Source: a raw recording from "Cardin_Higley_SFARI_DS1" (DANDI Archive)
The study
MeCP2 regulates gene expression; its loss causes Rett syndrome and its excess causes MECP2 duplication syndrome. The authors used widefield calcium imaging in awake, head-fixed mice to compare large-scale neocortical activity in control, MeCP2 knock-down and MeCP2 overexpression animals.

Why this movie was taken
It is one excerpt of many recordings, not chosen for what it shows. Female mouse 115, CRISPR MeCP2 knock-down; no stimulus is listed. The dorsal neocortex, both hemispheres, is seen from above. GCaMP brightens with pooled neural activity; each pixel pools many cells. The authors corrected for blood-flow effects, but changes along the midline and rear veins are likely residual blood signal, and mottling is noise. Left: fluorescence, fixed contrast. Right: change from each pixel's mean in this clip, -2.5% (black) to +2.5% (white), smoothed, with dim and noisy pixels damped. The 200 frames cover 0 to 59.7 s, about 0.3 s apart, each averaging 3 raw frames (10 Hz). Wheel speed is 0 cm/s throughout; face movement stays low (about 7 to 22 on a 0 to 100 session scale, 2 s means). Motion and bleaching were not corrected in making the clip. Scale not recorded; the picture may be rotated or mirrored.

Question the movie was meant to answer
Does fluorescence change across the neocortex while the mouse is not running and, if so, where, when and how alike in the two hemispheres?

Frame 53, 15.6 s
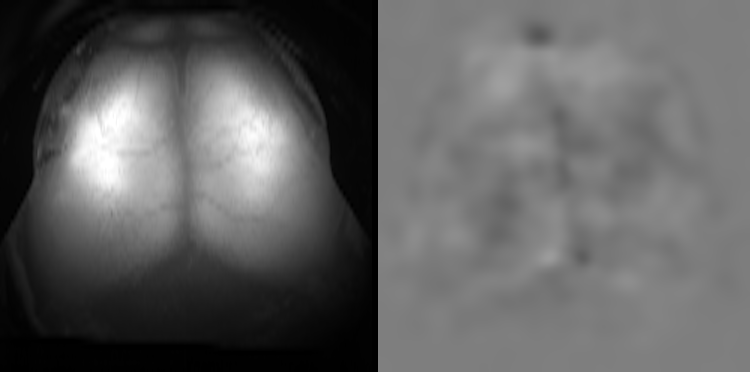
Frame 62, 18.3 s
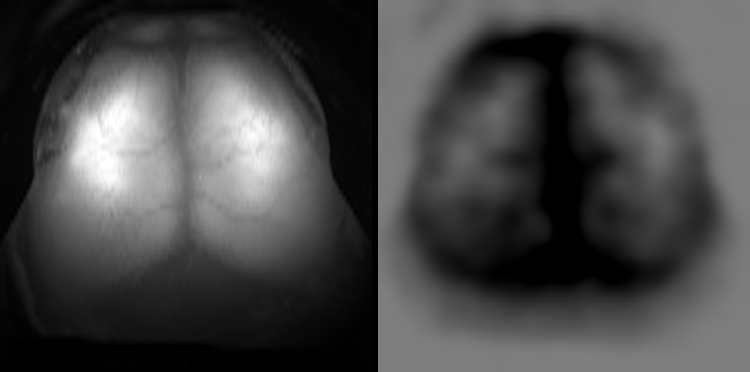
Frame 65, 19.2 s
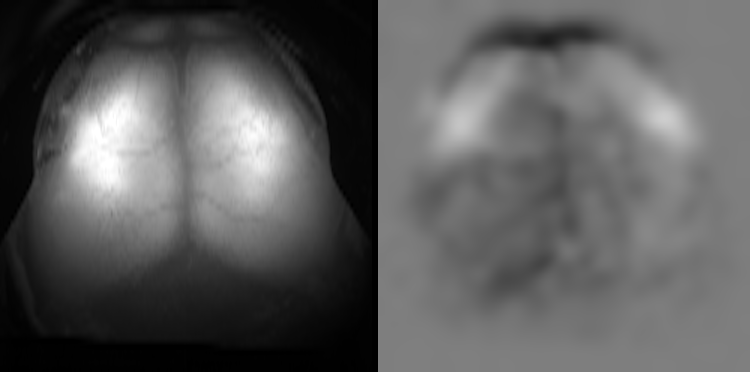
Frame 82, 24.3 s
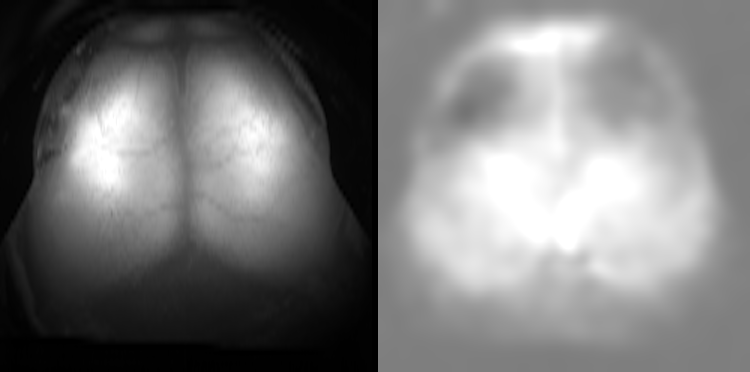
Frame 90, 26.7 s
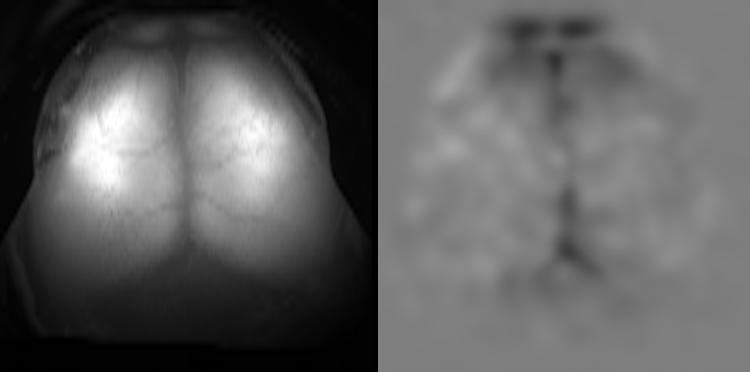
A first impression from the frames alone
A strong posterior burst leaves the anterolateral cores out, and they then dip below average as it ends. At 24.3 s central parietal and retrosplenial cortex reach the display limit, while matching anterolateral cores stay near average and show as dark islands on both sides. At 25.2-25.5 s those cores fall below average although the veins are still light, so venous darkening cannot make them dark. A paired anterolateral dip also follows the 11.4 s burst by about 1 s (12.3-12.6 s). At 46.2-46.8 s the cores dip during and after a posterior rise that is probably mostly blood. The 50.7 s rise breaks the pattern: the cores are less raised at first, then climb. Inference: rear recruitment may leave, or briefly suppress, a separate anterolateral network. Because front and rear correlate positively over the whole clip, this would be a feature of particular events and not steady opposition.

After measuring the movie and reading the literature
Rear bursts weakly recruit front; no suppression shown
In a resting mouse, three of six bursts at the back of the cortex left two matching front-side patches far dimmer than expected, but the dip that followed one of them was mostly a fall shared by the whole cortex and did not recur more often than chance.

The suppression half of the claim failed its main test. Over six posterior bursts, raw anterolateral (AL) signal 0.6-1.5 s later averages slightly above the clip mean, and about 80% of time-shifted controls are equal or lower. Four other movies, with 35 bursts, show no raw dip in that window. A calcium-insensitive channel, which the first reader named as decisive, is not available.

The contrast is real. At 24.3 s both hemispheres brighten, most strongly over medial parietal and retrosplenial territory, while paired AL cores stay near the clip mean. Unclipped dF/F gives about 2.65% posteriorly and 0.06/0.57% in the cores. AL is more than 2.8 SD below its usual relation to posterior signal at 3 of 6 bursts. Area names are inferred from position.

The cores were not silent. From 23.4 to 24.3 s they rose 1.3-1.9 points, about 0.36-0.53 of the posterior rise. AL rose against 0.9 s earlier in 5 of 6 bursts here and 36 of 41 over five clips. At 25.2 s posterior, visual, motor and AL cortex all fell by 0.6-1.2 points in one frame; AL crossed the clip mean because it started lower. 'Below average' also depends on this 60 s excerpt.

Some measurements go the other way. The 12.3 s fall, 1 of 6, is larger in AL. AL remains low through the 24.3 s burst after sinus and rear signal is removed. With global signal removed, the later mean is -0.20, borderline at 0.08. The same mouse's mostly running clip has a residual dip at 1.2-2.1 s (0.01-0.04, uncorrected), though it lacks AL sparing at the peak. Part of the peak contrast is selection, since choosing AL peaks gives the reverse gap.

Image movement looked threatening (r = -0.95), but a motionless simulation produced the same shifts. Blood is harder to dismiss: sinus and posterior signals move together, and the 46.2 s burst nearly vanishes after sinus/rear regression, although the 24.3 s contrast survives.

The best account is a shared fluctuation plus separable bilateral front and rear patterns; its cause is untested. A similar component appears in resting control 02, so nothing here ties it to MeCP2. The nearest opened paper, PMC13345138, reports opposed anterior and posterior patterns in awake mice. What remains new is a description of 3 of 6 bursts in one clip. No source paper was found.

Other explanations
1. Brief suppression of AL by, or with, posterior recruitment (about 10%). For: residual near -3 SD at 3 of 6 peaks; AL-weighted drop after 1 of 6; low AL after sinus/rear regression; borderline global-regressed dip; late residual dip in the same mouse's other clip. Against: no raw triggered dip in this clip or in 4 others at 0.6-1.5 s; AL above its earlier level after 5 of 6 bursts; falls mostly shared.

2. Residual blood signal or imperfect correction makes the islands (about 18% as main cause; it probably contributes). For: sinus correlates +0.78/+0.82 with posterior ROIs; the dim lower margin also brightens (r +0.77 with posterior); after sinus regression alone, mean AL at burst peaks is no longer raised (-0.05); at 46.2 s the posterior residual is only +0.18 after sinus/rear regression, so that burst may be largely blood. Against: the 24.3 s contrast survives that regression (posterior +0.97, AL -0.65); changes occur within 0.3-0.9 s.

3. Image movement (under 2%). Registration shift follows the contrast at r = -0.95, but a motionless simulation gives the same shift (r = 0.998). Vessel-scale shifts are at most 0.01 px; that method read a 0.3 px control as 0.11, so true vertical movement is about 0.03 px or less. A 0.05 px shift would change AL by 0.14%; translation explains 7-18% of the maps.

4. Display clipping: excluded for the islands by unclipped recomputation.

5. Excerpting and averaging. dF/F is against this clip's mean, so 'below average' depends on the 60 s excerpt and is not a true baseline. Each frame averages three raw frames, so order within 0.3 s is unknown. Smoothing blurs edges. These can create the apparent crossing below zero, but not paired islands within one frame.

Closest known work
Nearest: PMC13345138 (opened, passages read), voltage widefield imaging of awake mice. Same: within-hemisphere anticorrelation between anterior and posterior regions, mostly symmetric slow co-activation patterns, state/anti-state pairs, broadly two anticorrelated pairs. Differs: voltage, global signal removed, no burst-triggered dip test, no MeCP2 manipulation. Left as new: only a description of AL sparing in 3 of 6 bursts in one clip, with an unproved dip.

PMC5648115 (opened, passages): GCaMP6 connectivity. Same: front/rear opposition after global regression. Differs: strong form under ketamine/xylazine in the delta band, not seen awake; static connectivity, not events.

PMC11116703 (opened, passages): independent components of widefield calcium. Same: separate retrosplenial, parietal, visual, somatosensory and motor components. Differs: anaesthesia depth; retrosplenial components least common awake.

PMC5401891 (opened, passages): voltage slow-wave motifs. Differs: propagating waves, not spared AL cores.

PMC6510533 (opened, passages): bilateral ongoing fluctuations strongest near the midline. Differs: task setting, no sparing analysis.

PMC7213975 (not opened, seen): MeCP2 loss in VIP interneurons.

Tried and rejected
Motion: rejected by motionless simulation and vessel-scale registration. Clipping: rejected by left-panel dF/F. Sinus blood alone at 24.3 s: does not remove the islands. Raw post-burst dip at 0.6-1.5 s: not found in this clip (6 bursts) or 4 others (8, 9, 12, 6 bursts), checks. As positive control, the same method detects raised raw AL at the burst peak (shift fraction 0.99-1.00 in all five clips). Dips of about 0.2% could be missed. Limits: ROIs hand-placed without an atlas; shifts within one clip are not independent; comparison clips include running except control 02, cut to its stationary part.

